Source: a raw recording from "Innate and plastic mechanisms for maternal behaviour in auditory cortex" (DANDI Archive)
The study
Virgin female mice can learn to retrieve isolated pups, which emit ultrasonic distress calls, while co-housed with a mother and litter. The authors imaged calcium in excitatory or inhibitory neurons of female auditory cortex during pure tones, recorded pup calls, and calls morphed faster or slower, asking how much sensitivity to pup calls is innate and how experience and oxytocin shape it.

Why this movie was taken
It is one of many recordings collected to compare sound responses across cells, animals and experience; it was not chosen for what it shows and may be uneventful. Mouse EV86 (C57BL/6) is a pup-experienced, co-housed virgin; right auditory cortex, in vivo. Pure tones in half-octave steps were played, but sound times are not stored. Two-photon imaging of a calcium indicator (type not recorded) in excitatory neurons: a cell brightens as calcium rises with firing. One grey panel, 230 frames, 0 to 58.62 s, about 3.9 frames per second, from raw frames 1133-1366 of 1450. A 5-frame (1.3 s) running mean and 1.1 px smoothing blur brief events. Motion and bleaching are uncorrected; flickering grain is photon noise. Contrast is fixed within this movie (gamma 0.85), so brightness cannot be compared between movies. Scale is unknown; the picture may be rotated or mirrored.

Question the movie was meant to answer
Which excitatory cells, if any, change in brightness while tones are played, when, and how does their activity compare across the field?

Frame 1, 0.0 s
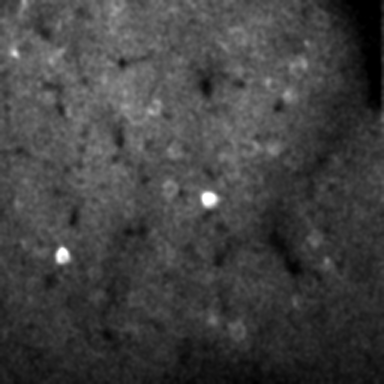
Excitatory neurons of the right auditory cortex lie here in living tissue, embedded in neuropil, the mesh of dendrites and axons whose indicator gives the diffuse glow between cell bodies. Several somata appear as faint rings because the indicator fills their cytoplasm and is largely kept out of the nucleus. Blood vessels carry no indicator, so they probably account for the dark spots and streaks, and the larger shadowed bands may lie beneath surface vessels.

In auditory cortex generally, thalamic and local inputs drive a neuron to spike when a tone falls in its preferred range. Voltage-gated channels then admit calcium, and fluorescence rises quickly and decays more slowly as calcium is cleared. Inhibition keeps such responses sparse, and neighbouring cells often differ in tuning. The tones probe which cells respond in this pup-experienced virgin.

At this moment most somata barely exceed the neuropil, consistent with low calcium and little recent firing. Two compact cells are far brighter and filled across the nuclear region. They may be strongly active, but heavy expression or poor health with chronically raised calcium would look the same. One frame cannot separate these; a rise and decay would point to activity, whereas steady brightness would favour the other explanations.

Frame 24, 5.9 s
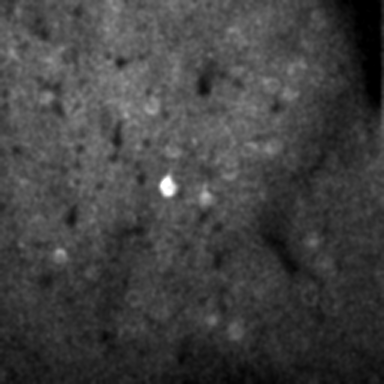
A third excitatory neuron has fired strongly while the two bright cells recover, so activity passes between individual cells rather than across the whole population. The two bright somata fade over about 3 to 5 s, as expected when firing stops or slows and calcium is pumped out or buffered. This settles the earlier doubt: constant overexpression or chronically high calcium would not fade while neighbours hold steady.

The third cell, a faint ring at 1.0 s, shows slightly more of its upper process at 2.0 s, fills brightly by 3.1 s and stays high, easing slightly by 5.9 s. Two thin processes light up with it, probably dendrites in which back-propagating spikes admit calcium. The one pointing toward the fading neighbour does not show a connection.

The sustained brightness suggests a burst or repeated spikes. Different tone preferences could explain the sequence, but without sound times spontaneous firing remains possible. Most other somata stay near baseline, consistent with sparse activity.

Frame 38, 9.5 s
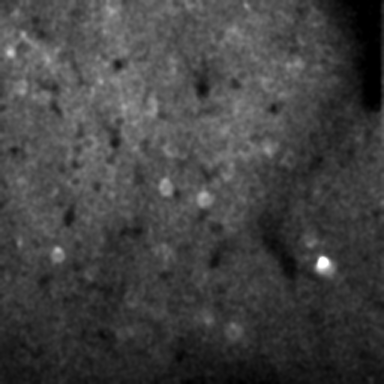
Strong firing has passed to another excitatory neuron beyond the large vessel shadow, while the third cell recovers. The new cell is barely raised at 8.2 s and intensely bright by 9.0 s, as expected when a burst of spikes admits calcium faster than it can be cleared; averaging blurs the exact onset. The third cell fades from about 6.4 s to a modest glow at 9.5 s, as its calcium is cleared over roughly 3 s.

Weaker activity is also scattered. A soma below the third cell rises near 7.2 to 7.7 s and mostly fades by 9.0 s, and a tiny spot, possibly a dendrite cut in cross-section, brightens only around 6.4 to 7.2 s. From about 9.0 s the left-edge soma regains brightness and the central soma rises slightly with it, the same two cells that were bright at the start. A spot at the far left edge, already moderately bright in the first two seconds, rises again at 9.5 s with a thin process beside it. Several faint rings dim and vessel profiles shift, suggesting slight focus movement, so the smallest changes remain uncertain. Different tuning could produce this sequence, as could shared input or spontaneous firing.

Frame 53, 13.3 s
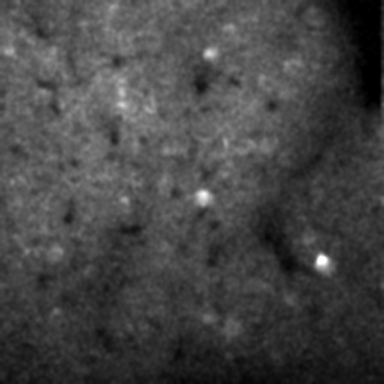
Excitatory neurons now fire in small, partly overlapping groups. By 10.2 s a soma beside the upper vessel brightens from background, together with the spot and thick process at the far left edge. The left-edge soma peaks at 10.0 s in the same second, so at least three separated sites rise together and the far-edge signal is a real transient. A shared tone or common network input could drive them together, though chance remains possible. The upper soma stays high to about 12 s, then fades. A faint curved process near it is probably its dendrite.

A second set follows near 12 s. A thin process with a swollen end, perhaps a dendrite crossing the plane, lights up as a small soma peaks. The central soma, back near its resting glow at 11.3 s, rises again and is strongest near 12.8 s, indicating renewed firing, and the left-edge soma gives a much smaller rise with it. The third cell, the central soma's neighbour, keeps dimming, so adjacent cells act independently.

The neuron beyond the vessel shadow dips, then brightens again, suggesting repeated spiking. Blurring at 13.3 s may exaggerate the last fades.

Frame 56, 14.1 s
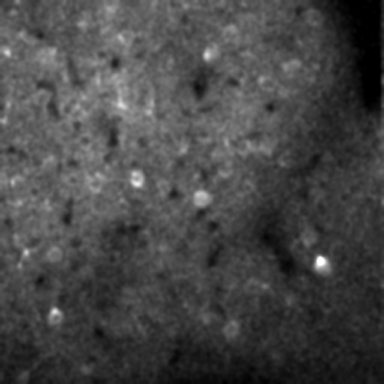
Two more excitatory neurons probably begin firing together while earlier ones recover, so activity again recruits a few separated cells. One soma between the central cell and the left edge is nearly indistinguishable from neuropil at 13.3 s, forms a ring by 13.6 s and is bright by 14.1 s; another, far below it, climbs over the same frames. A short beaded process just outside the left-edge soma, probably a dendrite, brightens alongside them while that soma shows only a fading ring. Shared tone drive or a network event could explain the timing, though averaging hides any lag under about a second.

Both new cells keep dark centres, as expected when calcium rises in indicator-filled cytoplasm around a nucleus that largely excludes it. The tissue slides sideways by roughly a quarter of a soma's width between about 12.5 and 14 s, so a new plane entering focus probably contributes to these appearances; other rings gain far less brightness, which favours some real calcium rise.

The central soma dims as its calcium is cleared, while the neuron beyond the vessel shadow stays bright, suggesting continued spiking or slow clearance.

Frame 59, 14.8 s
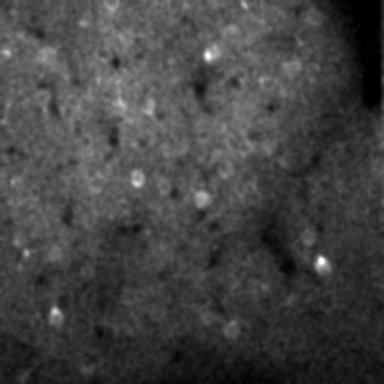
The two newly recruited excitatory neurons dip together after their first rise. The soma between the central cell and the left edge is brightest at 14.3 s and has lost about a quarter of that brightness by 14.8 s; the soma far below it peaks in the same frame and loses slightly less, and the beaded process fades in parallel. All three stay well above the neuropil. Calcium beginning to clear after a shared drive would do this, but so would a small focus movement affecting them alike.

The left soma's dark centre also becomes less distinct. Calcium spreading into the nucleus is possible, but nearby inactive rings blur while another faint ring appears beside it, so a small focus shift is more likely and may account for part of the dimming.

The soma beside the upper vessel regains some brightness, perhaps through a few further spikes, though the same shift could contribute. The neuron beyond the vessel shadow remains intensely bright with only slight decline, so calcium stays high there, while most other cells remain near baseline.

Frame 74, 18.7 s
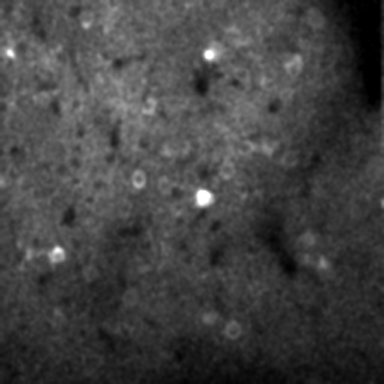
Excitatory neurons here hand over to a new set that rises almost together. The soma beside the upper vessel nearly recovers by 16.9 s, then surges from 17.4 s, a clear repeat response. Within the next second the central soma, the left-edge soma and the far-edge body all climb: the central soma is only slightly raised at 17.9 s and intensely bright by 18.7 s, suggesting a strong burst. The central and left-edge cells also brightened together near 9.5 s, so recurring shared input, whether from tones or the network, becomes more plausible.

The earlier set clears. The neuron beyond the vessel shadow finally sinks to a modest glow by 18.7 s. The left soma and the one far below it both revive slightly around 15.6 to 16.4 s, through renewed spikes or a focus shift, before fading; the lower one approaches baseline only by about 18.7 s.

The beaded process that lit near 14 s flares again from about 16.9 s and peaks at 17.9 s, before the left-edge soma fills with a thin process joining them. It is probably that cell's dendrite, where local input could raise calcium first, but near 14 s it brightened while the soma was fading, so it may belong to another cell.

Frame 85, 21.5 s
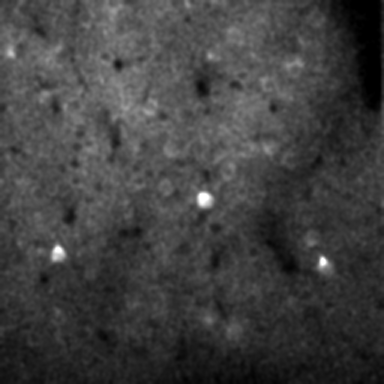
The active set of excitatory neurons turns over again, with some cells sustaining high calcium while others clear it. The central soma stays intensely bright and only eases by 21.5 s, and the left-edge soma remains bright beside it in time, so both probably keep spiking or clear calcium slowly. The far-edge body that rose with them loses about half its brightness by 21.5 s. The soma beside the upper vessel fades steadily from about 19.7 s and is nearly at baseline by 21.5 s, ending its repeat response. The neuron beyond the vessel shadow re-brightens by 21.0 s and more at 21.5 s, suggesting renewed firing. A thin process at the lower-left edge, probably a dendrite, brightens only around 19.7 to 20.0 s.

The left soma holds its ring until 20.5 s, then vanishes within about a second as a fainter neighbouring ring emerges. Its comings and goings follow fine changes in the surrounding tissue closely, so focus movement probably contributes. The left-edge cell's process also disappears, perhaps for the same reason.

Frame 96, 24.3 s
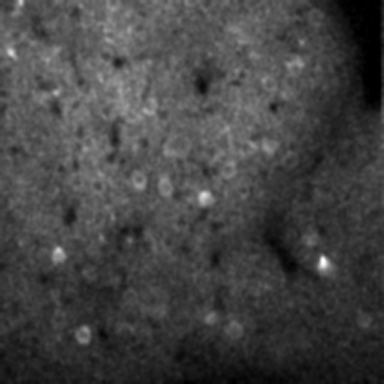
Two strongly active excitatory neurons clear their calcium while others begin to rise. The left-edge soma dims gradually from 21.5 s. The central soma stays very bright until about 23.0 s, then falls to a moderate glow by 24.3 s, so firing has probably stopped or slowed in both. Their parallel decline matches their joint rise near 18 s. The neuron beyond the vessel shadow remains intensely bright, consistent with continued spiking.

The third cell, the elongated soma between the left and central cells, strengthens from about 22.5 to 23.8 s and holds, but gains less than a fifth of its earlier burst, so this may be modest firing or a small focus change.

At 24.3 s the left soma reappears as a bright ring, and another ring-shaped soma climbs near the lower dark margin. That lower cell lies about two cell widths from the one active near 14 s, which stays at baseline, so it is a different neuron. It begins to rise by about 23.3 s, before the left soma returns. Another faint ring appears beyond the vessel shadow and fine tissue detail sharpens, so a returning focal plane may explain much of the left soma's reappearance.

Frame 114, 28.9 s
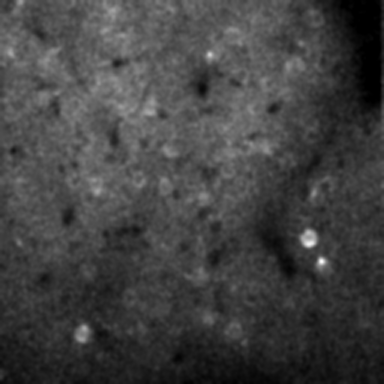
Local pairs of excitatory neurons fire in turn as the earlier active cells recover. The left soma and the ring-shaped soma near the lower dark margin peak together at about 25.1 s, the lower one more strongly. The left soma then sinks into the neuropil by 26.1 s and returns at 27.6 s, while the lower cell only dips and climbs again to 28.9 s, so after their shared peak they separate. The central and left-edge somata sink close to the neuropil by about 27.4 s, consistent with calcium clearance.

A soma just left of the left soma, a faint ring at 26.6 s, fires strongly: it peaks at 27.6 s and is nearly lost by 28.9 s. The left soma brightens more modestly alongside it. Both rings blur as they fade, so focus drift probably exaggerates the speed.

Beyond the vessel shadow, the persistently bright neuron declines to a low near 27.9 s, then brightens from 28.4 s just as its faint neighbour surges and a curved process, probably a dendrite, appears nearby. Shared tone drive or local network input could recruit both, though chance remains possible. The soma beside the upper vessel also stirs near 28.2 s, visible mainly as its compact bright core.

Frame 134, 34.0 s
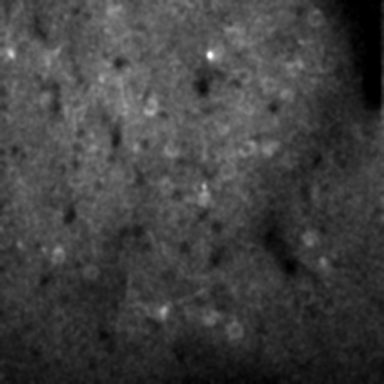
The two excitatory neurons beyond the vessel shadow stop or slow their firing at different times, so their earlier joint rise did not lock them together. The rounder soma peaks near 29.4 s, loses half its rise by 30.7 s, then declines slowly; its compact neighbour stays bright until about 31.5 s before fading. The curved process also peaks near 29.7 s and fades with the rounder soma, as a dendrite of that cell might. The soma near the lower dark margin clears by about 31.5 s.

New activity is scattered. A thin forked process, probably dendritic, flares only around 30.7 to 31.5 s. The soma beside the upper vessel keeps a low glow until about 30.7 s, nearly vanishes, then fires again by 33.3 s. By 34.0 s a lower soma brightens with long thin processes, probably dendrites, while the left-edge soma and the far-edge body return within the same second or so. A tiny spot touching the left-edge soma brightens about a second earlier. It lies closer to the soma than the beaded process that flared near 17 s, and that process stays dark, so these are two different structures and the case for a dendrite that leads its soma is not strengthened. Sharper rings elsewhere suggest a focus shift may exaggerate the late appearances.

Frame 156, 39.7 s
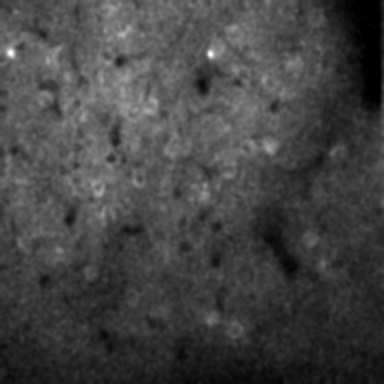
One excitatory neuron on the near side of the vessel shadow fires a strong, brief burst. Its soma is faint at 34.0 s, bright by 35.1 s and peaks near 35.8 s, then clears calcium over about 3 s to a modest glow. A thin process toward the vessel shadow brightens and fades with it, probably a dendrite invaded by back-propagating spikes. The ring-shaped neighbour touching it barely changes, so this burst does not spread to adjacent cells.

The burst is not isolated in time. The soma beside the upper vessel, dipping at 34.6 s, surges again at 35.1 s, and the body at the far left edge steps up by 35.3 s. Shared tone drive or a network event could recruit all three, but they recover differently: the upper soma stays high through 38.7 s before shrinking, which suggests separate firing or clearance. The lower soma and its long processes fade to near the neuropil by about 36 s.

The far-edge body dips, then rises again at 37 to 38.4 s together with the left-edge soma; the left-edge soma clears sooner while the edge body stays bright. These two also rose together near 10 and 18 s. Rings emerging at 39.7 s, as others blur, probably reflect a focus shift.

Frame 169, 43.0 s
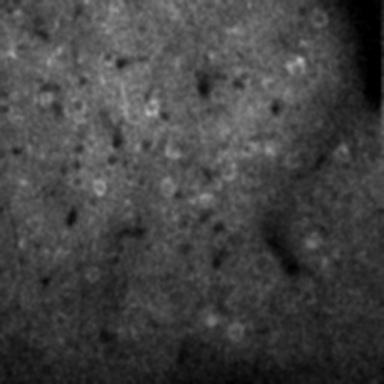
Two neighbouring excitatory neurons left of centre rise together and then diverge, the same adjacent pair that was active near 27 s. Both rings brighten by 40.2 s. The right one, the left soma of earlier, fades from about 41 s and is nearly lost by 42.5 s, while its neighbour climbs again to a peak near 42.0 to 42.5 s, which suggests further spikes in that cell alone. Repeated joint onset would fit shared tone or local input, though both onsets also coincide with similar changes in the surrounding tissue, so a returning focal plane could create part of the pairing.

The neighbour's sharp drop by 43.0 s is faster than the roughly 3 s clearance seen in other cells. The third cell's ring emerges nearby as the right one disappears, so a shifting plane probably contributes to the losses.

The soma beside the upper vessel dims steeply between 40.7 and 42.0 s and the far-edge body more gradually, consistent with calcium clearance. Toward the dark upper corner a ring-shaped soma looks brighter near 43 s, but it has wavered over the same range since the start, so firing cannot be inferred.

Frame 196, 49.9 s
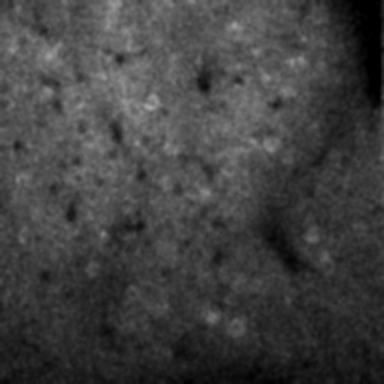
The central excitatory neuron fires a strong, isolated burst and then recovers, while the rest of the population stays quiet. Its soma is only slightly raised at 44.0 s, is by far the brightest cell at 45.3 s, loses most of that gain by 46.6 s and is near its starting level by 48.6 s, as calcium is cleared over about 3 s. The same cell stayed bright for several seconds near 19 to 23 s, so this is probably a shorter spike train. Its repeated responses could reflect a recurring preferred tone, but spontaneous bursting would look similar.

The left-edge soma, which brightened with the central cell near 9.5 and 18 s, stays at baseline this time, so the two are not bound to fire together. The elongated third cell next to the central soma does not join it either, again showing that adjacent cells are driven separately. The left of the adjacent pair is gone by 44.0 s and does not return. Many rings and vessel edges soften near 48.6 s, so focus drift probably contributes to the later quiet. By 49.9 s no cell stands out strongly, which fits sparse activity.

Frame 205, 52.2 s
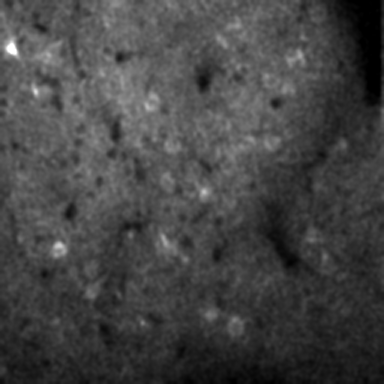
A quiet population re-engages as separated excitatory neurons fire nearly together. The compact body at the far left edge, active several times before, is indistinct at 51.5 s, a small spot at 51.7 s and by far the brightest at 52.2 s, consistent with a strong burst. The left-edge soma far below it rises over the same frames, keeping a dark nucleus, and the central soma rises slightly. The edge body and left-edge soma also rose together near 10, 18 and 38 s, so shared tone or network drive gains support, though no sound time can be matched to it.

A small spot beside a rounded soma below the edge body also brightens, while that soma barely changes; it is probably a dendrite or another cell's edge.

Activity began earlier elsewhere: a spot beside a small vessel appears by 50.7 s and largely fades by 52.2 s, and a slanted structure appears by 51.5 s and persists, at the site where a soma flared near 7.5 s. The tissue moves by nearly half a soma's width around 51 s, and new capillary profiles and faint rings appear, which may explain the weaker appearances, but most rings gain far less than the edge body.

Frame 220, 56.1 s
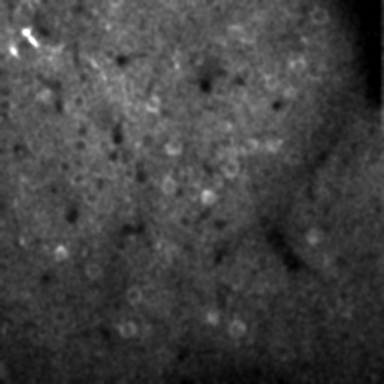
The strongly active excitatory cell at the far left edge dims, then a second structure beside it lights up. The edge body is brightest at 52.2 to 53.0 s and shrinks to a dim spot by 55.3 s, matching the roughly 3 s clearance seen earlier. A thick process with a swollen end appears from about 55.0 s and is intensely bright by 56.1 s, as the edge body partly re-brightens. The same process lit up with the edge body near 10 s but stayed dark during its rises near 19, 38 and 52 s. It could be a dendrite of that cell that enters the plane only at times, or a neighbouring neuron; no link is visible.

The left-edge soma eases from 52.7 s but stays raised, while a spot beside it flares only around 54.0 to 55.3 s. This is the site that brightened near 33.3 s just before the soma; here it follows the soma's peak, so it does not reliably lead. A thin forked process near the upper vessel, probably dendritic, brightens by 53.5 s and then fades.

The spot beside the rounded soma is gone by 53.5 s while that soma remains, favouring separate structures. The central soma rises again at 56.1 s, but rings sharpening elsewhere suggest focus contributes.

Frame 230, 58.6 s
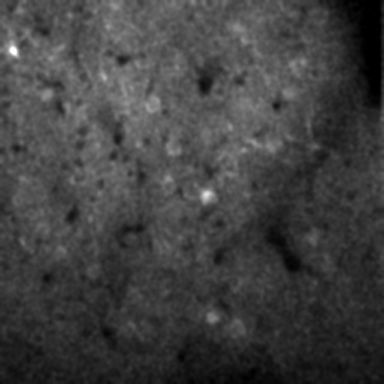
The bright structures at the far left edge change places, and two readings remain open. The thick process with the swollen end dims from 56.6 s and is nearly gone by 57.3 s, while the compact edge body grows brighter until about 58 s. Other rings blur over the same second, so a focal plane moving between parts of one active neuron could do this. The process faded almost as quickly near 10.5 s, however, and thin dendrites are expected to clear calcium faster than somata because they have more membrane for their volume, so rapid clearance plus renewed firing in the edge body is also possible.

The left-edge soma fades from about 56.6 s and is near the neuropil by 58.6 s, probably through clearance and focus together. The central soma stays moderately bright to the end although its neighbours blur, which favours genuine renewed firing, weaker than its earlier bursts. A small spot and a slanted process near the upper vessel, probably dendritic, brighten around 57.3 to 58.1 s, then fade.

The population thus ends sparsely active, with no link to particular tones established.

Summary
Excitatory neurons here fire sparsely. Spikes admit calcium, the soma brightens, and clearance usually dims it over about 3 s. Two cells, one central and one nearer the left edge, are bright at 0.0 s and fade by 5.9 s, so they were active rather than chronically loaded. They rise together again near 9.5 and 18 s and, weakly in the central cell, at 38 and 52 s, but the central cell bursts without its partner at 45.3 s. A body at the far left edge rises with the left-edge soma near 10, 18, 38 and 52 s. The soma beside the upper vessel, sometimes seen only as its compact core, fires near 11, 18, 33 and 36 to 39 s. The neuron beyond the vessel shadow fires from 9.0 s, clears by 18.7 s, fires again from about 21 s and fades after 31 s. One cell bursts at 35.8 s, and the field is quiet near 49.9 s. Focus drift makes some rings appear and vanish, most clearly the left soma.

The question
The movie answers this partly. It shows which cells change and when. The third cell (3 to 8 s), the central soma (0.0, 12.8, 18.7 to 23 and 45.3 s), the left-edge soma (0.0, 10, 18.7 to 21.5 and 52.7 s), the two neurons beyond the vessel shadow, the soma beside the upper vessel and the cell bursting at 35.8 s change most convincingly, because neighbours hold steadier. Most somata stay near the neuropil, as at 43.0 s. This fits awake rat auditory cortex, where sounds drive high firing in under 5% of neurons at any instant [PMC2214813]. Activity is staggered, yet rises in different cells coincide more often than independent timing predicts, even without the rings most affected by focus. Another animal's recording with much less tissue movement shows a similar excess, so drift need not be the cause. Without sound times, no rise can be assigned to a tone or separated from spontaneous firing.

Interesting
First, separated cells share rises. The central and left-edge somata follow each other closely (correlation about 0.8, weaker after 27 s), and the left-edge soma and far-edge body begin rising almost together several times. Shared tuning, network input or arousal could cause this. I am fairly confident of the coincidence, not its cause. Motion-corrected traces aligned to repeated tones and silent periods would separate these.

Second, calcium stays high for very different durations, and adjacent neurons often act independently: the central soma's 45.3 s burst recovers in about 3 s without its elongated neighbour, whereas the neuron beyond the vessel shadow stays bright for many seconds. Prolonged firing or slower buffering could explain the durations, and mixed local tuning, known in mouse auditory cortex [PMC7269667], the independence. Confidence is moderate. Cell-attached recording during imaging would test the first.

Third, a beaded process joined to the left-edge soma brightens before it at 17.4 s. Dendritic input might raise calcium before the soma spikes. But the same process lit near 14 s as the soma faded, and a second spot nearer the soma precedes it at 33.3 s yet follows it at 55 s, so no consistent lead is shown. Confidence is low. Faster volumetric imaging with a structural marker, and glutamate-sensor imaging, would show whether they belong together and which leads.

